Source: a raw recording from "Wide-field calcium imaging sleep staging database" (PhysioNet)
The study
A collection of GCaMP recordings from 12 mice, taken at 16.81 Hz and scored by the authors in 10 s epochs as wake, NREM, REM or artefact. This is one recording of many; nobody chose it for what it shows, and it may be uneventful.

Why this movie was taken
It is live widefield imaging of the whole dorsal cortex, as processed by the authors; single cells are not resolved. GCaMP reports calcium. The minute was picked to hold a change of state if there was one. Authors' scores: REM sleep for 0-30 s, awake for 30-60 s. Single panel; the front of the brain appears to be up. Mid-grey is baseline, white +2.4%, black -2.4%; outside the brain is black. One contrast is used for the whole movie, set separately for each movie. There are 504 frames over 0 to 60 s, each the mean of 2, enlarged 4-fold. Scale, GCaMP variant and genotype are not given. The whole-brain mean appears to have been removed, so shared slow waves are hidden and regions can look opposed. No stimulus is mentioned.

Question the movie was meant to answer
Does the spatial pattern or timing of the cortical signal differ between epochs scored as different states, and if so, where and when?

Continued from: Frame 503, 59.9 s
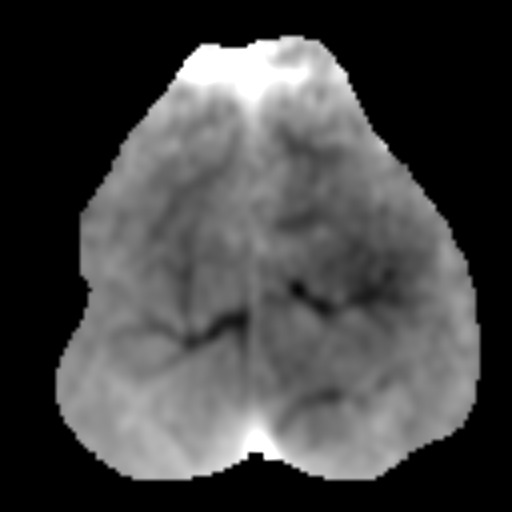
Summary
The cortex's neurons admit calcium when they fire and GCaMP reports their pooled activity, while callosal fibres and shared thalamic input probably keep matching areas together. During scored REM, posterior-lateral cortex of both hemispheres, probably higher visual, auditory or posterior barrel areas, stayed relatively active from about 1.5 to 10 s and had lost more than half of that by 14.6 s. Weak, shifting activity followed, then a visual dip from about 20 s that crossed the 30 s boundary. Lateral somatosensory cortex rose modestly from about 32 s and strongly from 35.4 s, one hemisphere leading by about half a second. It peaked near 37.4 s, fell steeply on the leading side, and was back to its earlier level on both by about 43 s; movement or touch probably drove it. Medial visual and retrosplenial cortex fell, more on one side. From about 38 s, surface vessels increasingly shaped the signal: parietal branches darkened and paled in mirror image to the frontal pole, suggesting blood redistribution, brain displacement or both. A one-sided somatosensory dip recurred near 47, 54 and 60 s.

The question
Partly. The REM-scored period had a paired posterior-lateral episode (1.5-10 s) and mostly weak, diffuse patterns (0.0, 29.8 s). The wake-scored period had a paired lateral somatosensory bout (35.4-37.9 s), a medial posterior dip (41.5 s) and sharper vessel-bound patterns (51.1, 59.9 s). None starts clearly at 30 s: the sharpest change comes at 35.4 s, the visual dip crosses the boundary, and frontal brightening occurs in both states. Nor do the patterns define a state. In two other recordings of this mouse, REM showed different posterior patterns; similar vessel-shaped signals appeared in its NREM, and bright instead of dark in another waking record. Elsewhere, retrosplenial cortex was the most active area in REM (PMC9653484), which was not evident here. The differences may reflect movement and blood flow as much as state. Scoring in 10 s epochs cannot time the awakening, and mean removal hides shared activity.

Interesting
1. Somatosensory cortex responded as a pair near 36 s, one side about 0.5 s ahead, but showed no clear paired bout with later suspected movements (48.5, 51.3-54 s). Early waking may have higher sensory gain, or the movements differed. Confidence is low. Whisker video and muscle recordings, with matched air puffs at set delays after awakening, would test this.

2. Parietal vessels mirrored the frontal pole after 42 s, and near 52.6 s vessels in both hemispheres darkened within about 0.1 s as the frontal veins reversed, too fast for dilation. A one-sided diffuse dip followed, peaking about a second later. Vessel involvement is fairly certain; whether displacement, venous pressure or vessel tone drives it is not, and constriction is what follows waking from REM in other mice (PMC7758068). Simultaneous haemoglobin reflectance, image registration and a calcium-independent fluorophore would separate these.

3. Medial visual and retrosplenial cortex kept falling as somatosensory activity subsided (37.9-41.5 s), in one hemisphere only. Local inhibition or lateralized behaviour could explain it, as could delayed blood absorption. Confidence in reduced firing is low. Haemodynamically corrected signals without mean removal, plus electrodes in both hemispheres, would test it.

